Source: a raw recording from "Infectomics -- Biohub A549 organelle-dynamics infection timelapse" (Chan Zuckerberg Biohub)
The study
The archive films live A549 human lung adenocarcinoma cells carrying a fluorescent organelle reporter and a viral-infection sensor, with and without flavivirus, on a combined label-free and light-sheet microscope. With this marker it holds nine uninfected fields (well A1) and nine Zika virus fields (MOI 5, well B1).

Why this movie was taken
It is one uninfected control field, with no virus or vehicle added, for comparison with the Zika well. It was not chosen for what it shows and may be uneventful. Top: fluorescence, green = SEC61B (endoplasmic reticulum), magenta = mCherry infection sensor. From general knowledge, not the record, such sensors are anchored in the endoplasmic reticulum and enter the nucleus once cut by the viral protease. Bottom: label-free phase, same field, one plane. 55 frames, 30 min apart, 3 to 30 h after the other wells were infected (taking the archive's time as the first frame); 0.186 µm per pixel. Fluorescence is a projection that may miss part of the cells' depth, at gamma 0.7 and fixed contrast; bright parts can saturate. Bleaching, drift and focus are uncorrected. Fields of a well may overlap.

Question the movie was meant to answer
Without virus, how do the endoplasmic reticulum, the sensor's location and brightness, and the cells' shape and number behave over about 27 h?

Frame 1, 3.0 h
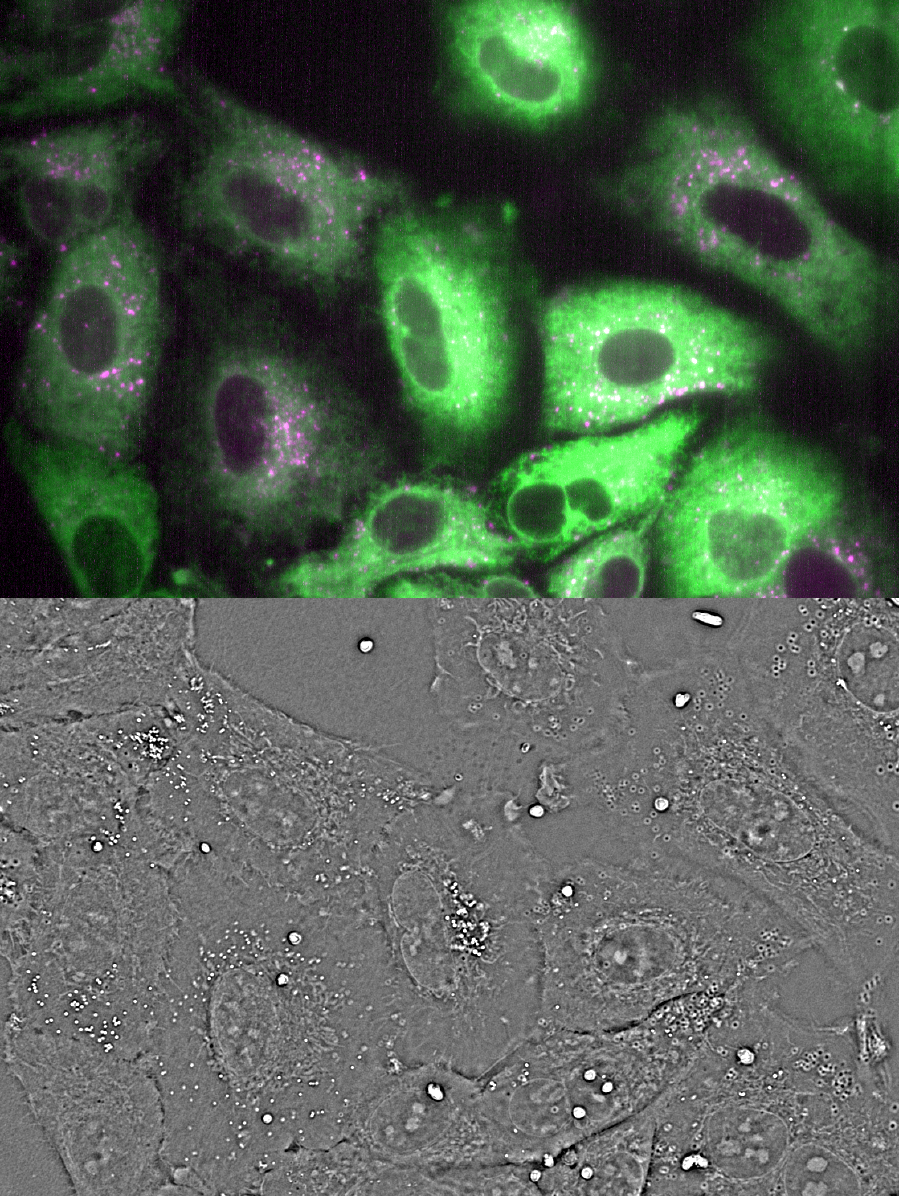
These A549 cells, an alveolar-type carcinoma line, carry two reporters. SEC61B, a subunit of the translocon through which new proteins enter the endoplasmic reticulum (ER), marks a membrane network continuous with the nuclear envelope. The mCherry sensor should stay on ER membrane until a flavivirus protease cuts it and frees mCherry to enter the nucleus, as in a similar published reporter (PMC9640912). Flaviviruses also build their replication sites from ER, so this uninfected field sets how much the network and sensor change by themselves over 27 h of growth, crowding and migration.

At the start the cells are spread, attached and subconfluent, with bare substrate between some of them. The ER is densest around nuclei, thins toward the edges and outlines several nuclear envelopes. SEC61B brightness differs severalfold between neighbours, probably from uneven reporter expression and cell thickness. One bright cell has two nuclear profiles with ER wedged between them, so it is binucleate or deeply lobed.

mCherry is mostly in cytoplasmic puncta, probably lysosomes, where mCherry resists degradation after the sensor is turned over. A weaker diffuse pool also fills many nuclei, plainest in a SEC61B-dim cell lying against a bright neighbour. Without protease this is baseline, perhaps unanchored sensor. In measurable cells it stays at about half to three-quarters of the mCherry level just outside the nucleus. Phase shows nucleoli and perinuclear granules, perhaps lipid droplets or lamellar bodies, and no cell is clearly rounded for mitosis.

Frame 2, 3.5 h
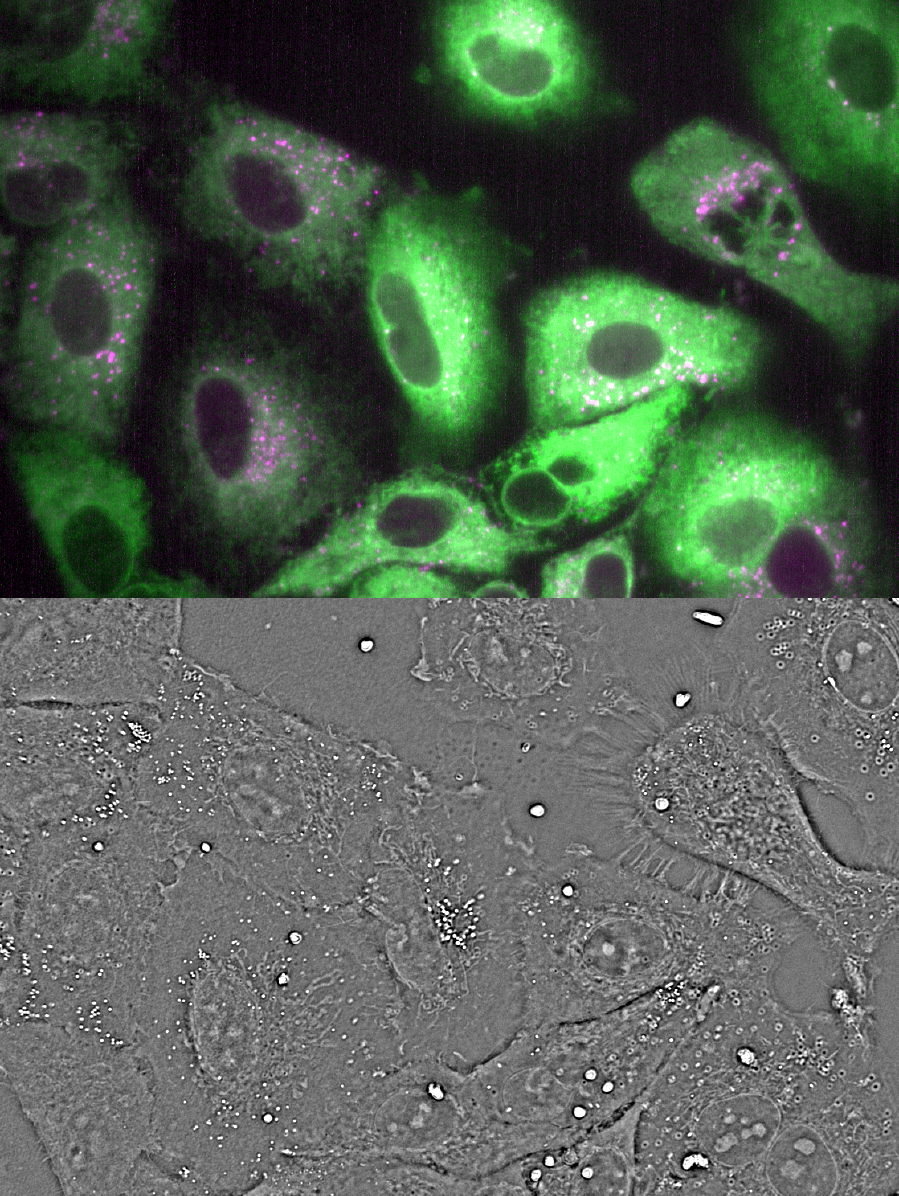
The low-SEC61B cell beside the gap has entered mitosis, probably prometaphase. Within 30 min its smooth oval nucleus and nucleoli have disappeared, so its nuclear envelope has broken down. SEC61B membrane now runs as spokes between several dark lobes. The lobes are probably condensed chromosomes that exclude ER, and the spokes may be membrane following spindle microtubules. Their star-like arrangement could mean a multipolar spindle, which is not rare in cancer lines, but a tilted or unfinished spindle would look similar.

The cell is also drawing in its margin, and phase shows many retraction fibres still attached to the substrate, which in other cells guide respreading. It remains elongated, so rounding is incomplete.

The mCherry puncta crowd around the chromosome region, mostly on one side, as expected if lysosomes collect near spindle poles. mCherry does not fill the lobes, so there is no sign of cleavage even without an envelope. Neighbours keep intact nuclei and cytoplasmic puncta, moving only slightly.

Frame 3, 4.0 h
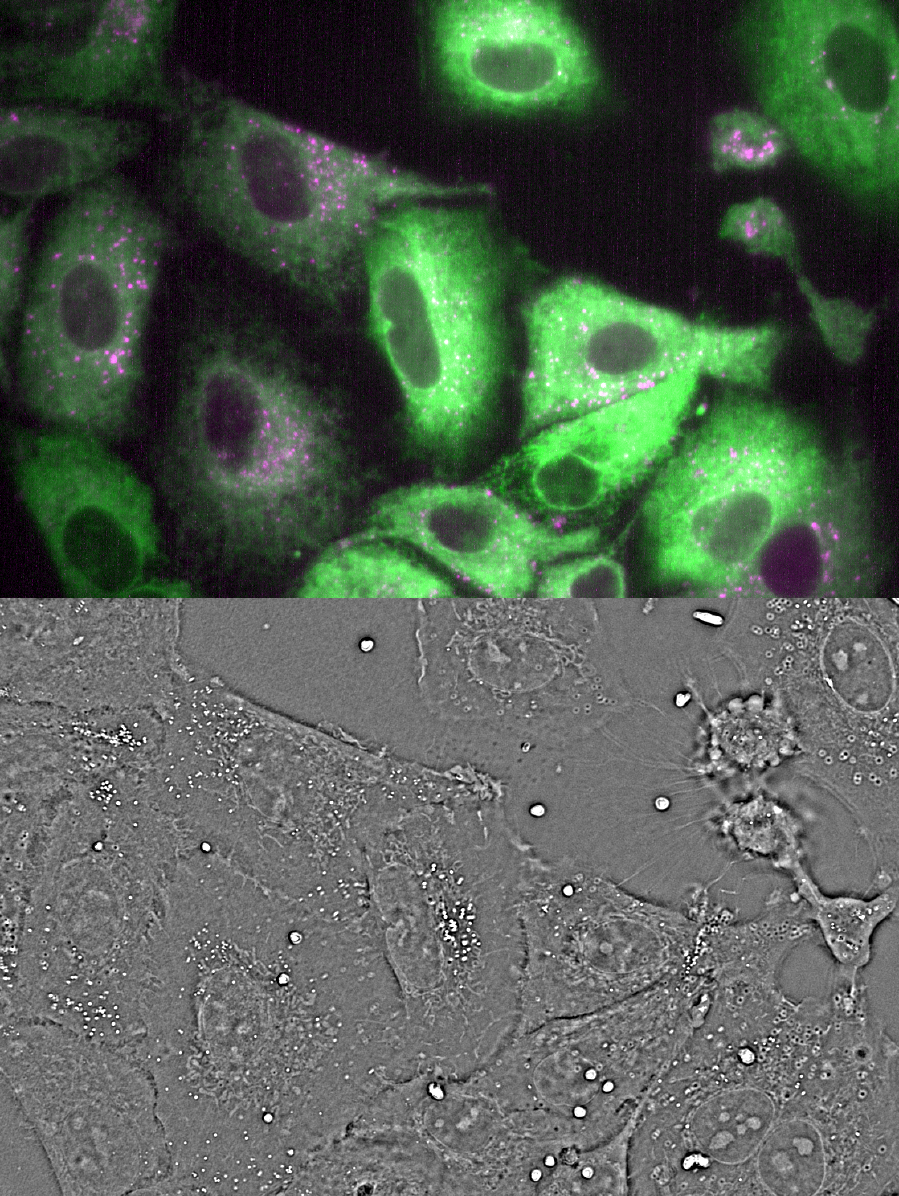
The mitotic cell has split, within 30 min of being seen without its envelope, into two small rounded bodies that phase shows blebbing. This fits late anaphase or cytokinesis, when cortical contractility forces out blebs. Both bodies inherited mCherry puncta. A third, flatter lobe joined to one by a thin stalk is probably the old adherent tail, as it lacks clear puncta, but a tripolar division remains possible. Neither body shows a distinct nucleus, so apoptotic blebbing is not excluded; respreading with re-formed nuclei would settle it.

The cell bordering the gap has pushed a narrow protrusion along its edge, with a ruffled tip in phase, and its puncta lie on that side of the nucleus. The SEC61B-bright cell below has fanned a protrusion toward the space vacated by the dividing cell. Both probably reflect migration into open substrate.

The apparently binucleate cell now shows only one clear profile; thick ER probably covers the second. No nucleus has gained mCherry.

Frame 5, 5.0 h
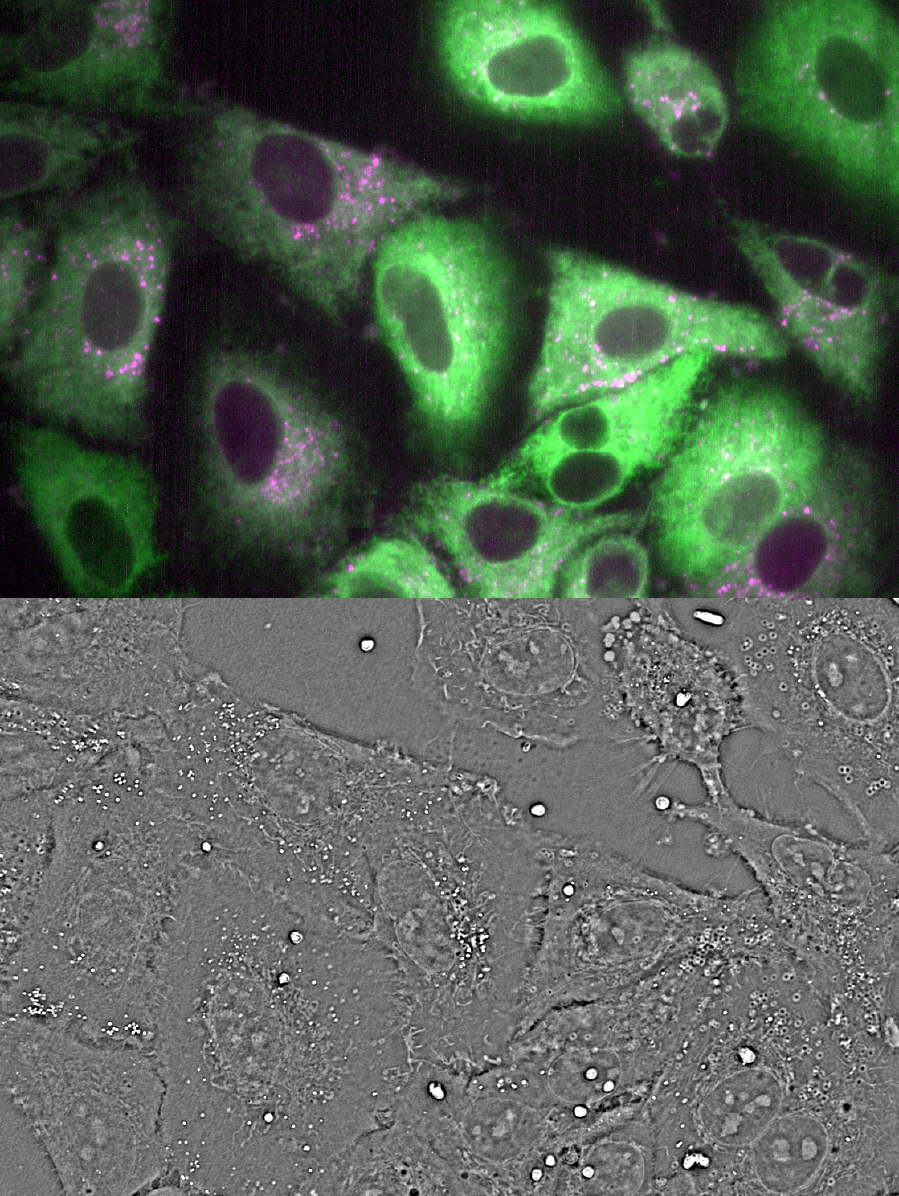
The mitotic cell has completed two living daughters, so apoptosis is now unlikely. Within 30 min of the blebbing stage the lower one was respreading, and SEC61B-rimmed nuclei in both show that ER membrane has re-wrapped the chromatin. The lower daughter flattened along the third lobe and absorbed it, so this was the old adherent tail rather than a third daughter. The upper daughter is slower, still compact with blebs at its far end, and a thin strand in phase still joins the pair, probably the intercellular bridge before abscission.

Both daughters have divided-looking nuclei: two unequal compartments with an ER septum in the lower, small lobes in the upper. This fits missegregated chromosomes after a faulty, perhaps multipolar, spindle, though early G1 nuclei can be lobed temporarily.

The SEC61B-bright cell shows its two ER-rimmed profiles again, so both persist. mCherry stays punctate, with no clear nuclear rise, even after envelope reassembly.

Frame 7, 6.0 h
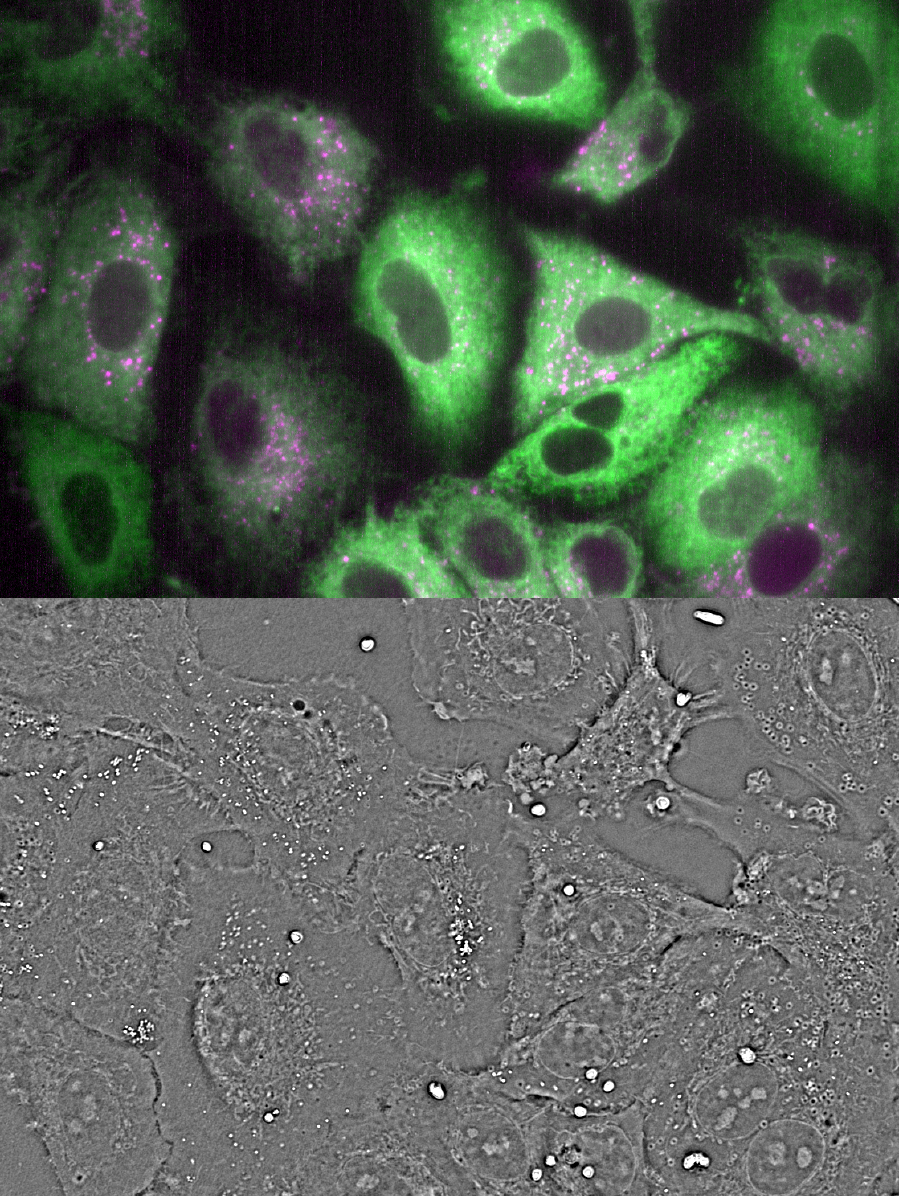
The two daughters are turning from division to interphase spreading and have moved further apart. The upper one flattened by 5.5 h and is now a polarised wedge, with a thin tail behind and mCherry puncta gathered toward its advancing, still blebbing end. Its nucleus is notched but more unified, so its early lobing was partly temporary. The lower daughter keeps two nuclear compartments, so missegregation remains likely there. Fine strands persist between them, but I cannot tell whether abscission is complete.

The low-SEC61B cell bordering the gap has withdrawn its protrusion and become compact, mostly in the last 30 min. The ruffle where its tip had been now carries ER of the brighter cell below, so one cell retreats as its neighbour explores the same edge; contact-induced retraction is possible.

In the cell with two nuclear profiles, the smaller has become angular, probably squeezed as the cell elongates against its neighbour. mCherry remains punctate, with no clear nuclear gain despite this remodelling.

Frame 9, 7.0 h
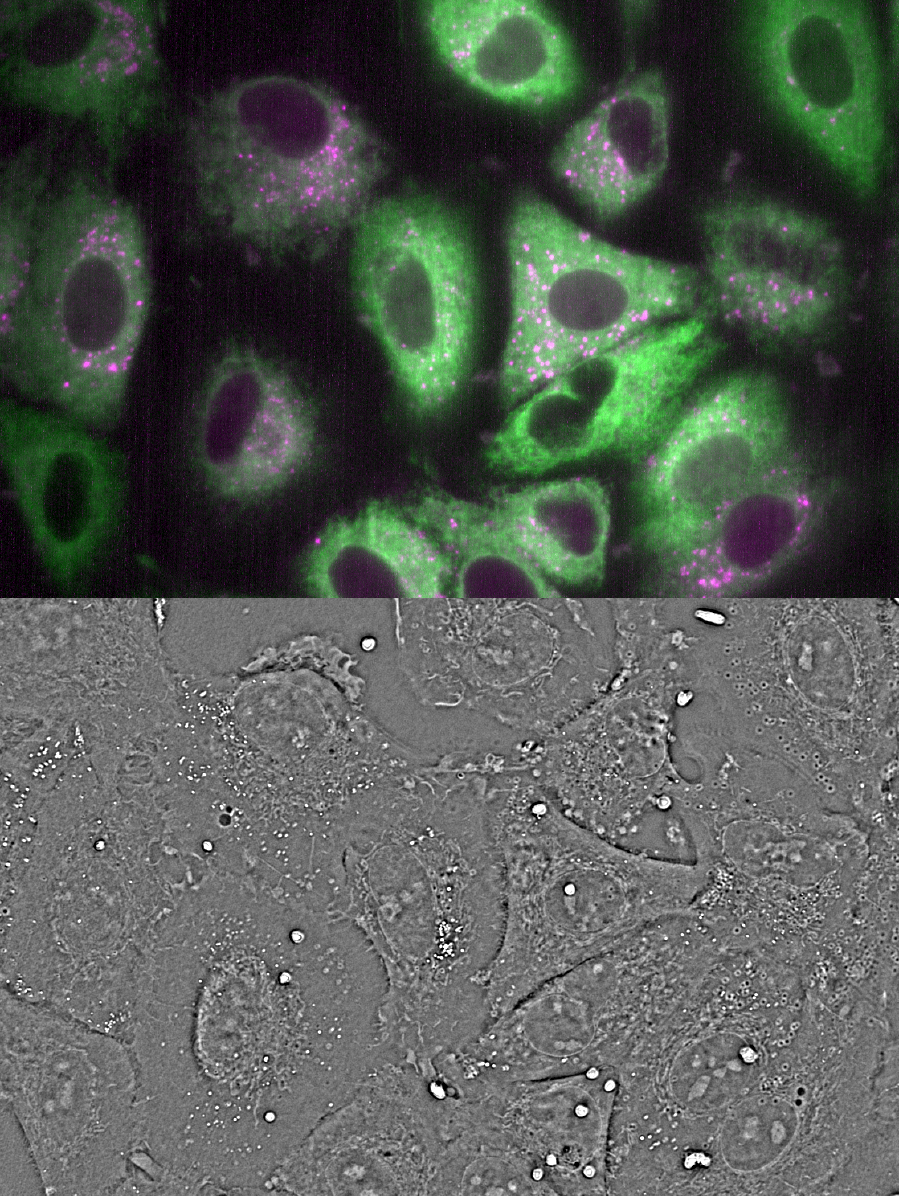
The low-SEC61B cell at the gap is still searching for a direction. By 6.5 h it had sent a long, ER-bearing protrusion toward the upper daughter, but by 7.0 h it had withdrawn most of it and was ruffling on the opposite side, with its nucleus shifted that way and mCherry puncta behind. Contact-induced repolarisation is possible.

Thin ER fades in most cells together at 7.0 h, a focal change that makes other retractions look larger than they are. The upper daughter looks more compact, but a faint trace of its thin process remains. The lower daughter's process and the septum in its nucleus also become indistinct, which says little about missegregation. The isolated cell's ER looks contracted, yet phase shows its broad margin in place, so the cell has not rounded.

In the supposedly binucleate cell, the ER wedge is now incomplete and the profiles join, favouring one deeply lobed nucleus, though overlapping nuclei could look the same.

SEC61B-dim cells keep the faint diffuse nuclear mCherry they had at the start, clearest beside a bright neighbour; this is virus-free baseline, perhaps unanchored sensor or background.

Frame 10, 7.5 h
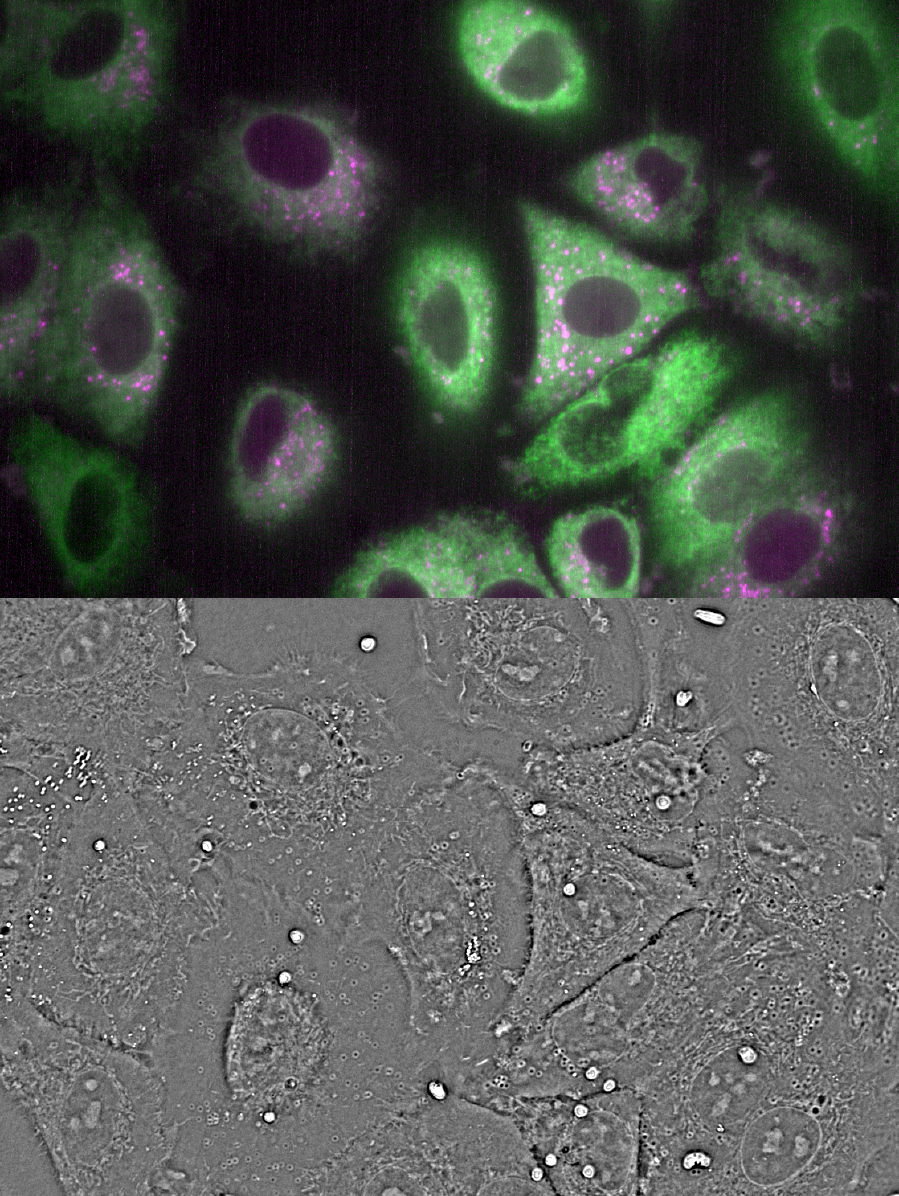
The two daughters are still reshaping, now in different ways. The upper one has respread crosswise, drawn out in phase to a pointed process at each end, while mCherry puncta crowd beside an indentation in its nucleus; centrosomal clustering of lysosomes would fit. The lower one has compacted away from its left neighbour. Its nucleus looks like a single notched profile, but its ER rim is indistinct, so missegregation is not settled.

The low-SEC61B cell at the gap has lost its thick ruffle, leaving a flatter margin, and its nucleus has fallen back relative to its neighbours, so that turn was not sustained. The cells' common displacement, about 5 µm in this half hour, is stage drift, not migration.

In the supposedly binucleate cell, the ER wedge is shorter and the profiles join broadly, again favouring one lobed nucleus.

The ER of the isolated and central oval cells looks narrower still, but their phase margins remain broad and thin ER is fainter across the field, so this is mostly focus rather than contraction. mCherry shows no new nuclear gain.

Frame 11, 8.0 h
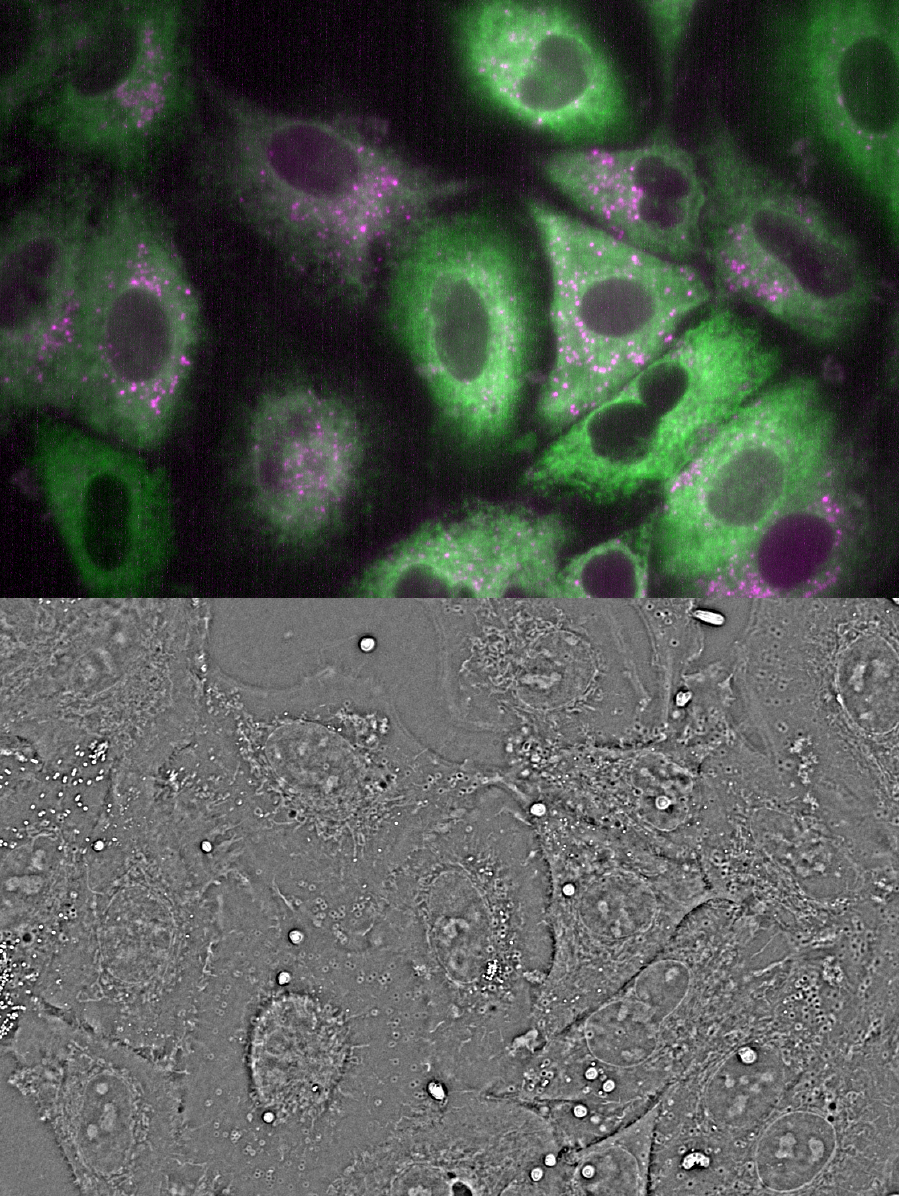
The supposedly binucleate cell now gives the clearest case for one deeply constricted nucleus. ER wraps two SEC61B-poor lobes but leaves an open neck between them, and phase traces one long outline; touching nuclei remain possible.

The upper daughter's nucleus again appears bilobed, with mCherry puncta crowded at the lobes' left, so its unification did not last or depended on the view. The lower daughter has flattened, and ER now frames one long nucleus without a septum. Only the upper daughter's lobing keeps missegregation plausible.

The low-SEC61B cell has drawn back from the gap, baring more substrate, while extending a thin process toward the upper daughter. Its puncta lie on that side, suggesting another repolarisation.

The isolated cell's ER and puncta now overlie its nucleus, and the spiky structures around its centre lie well inside a broad phase margin. They are probably mitochondria or ER tubules rather than retraction fibres, so the cell is still spread and not rounding for mitosis.

The oval cell's ER is broad again as thin ER returns across the field, so its narrowing was focal. mCherry shows no new nuclear gain.

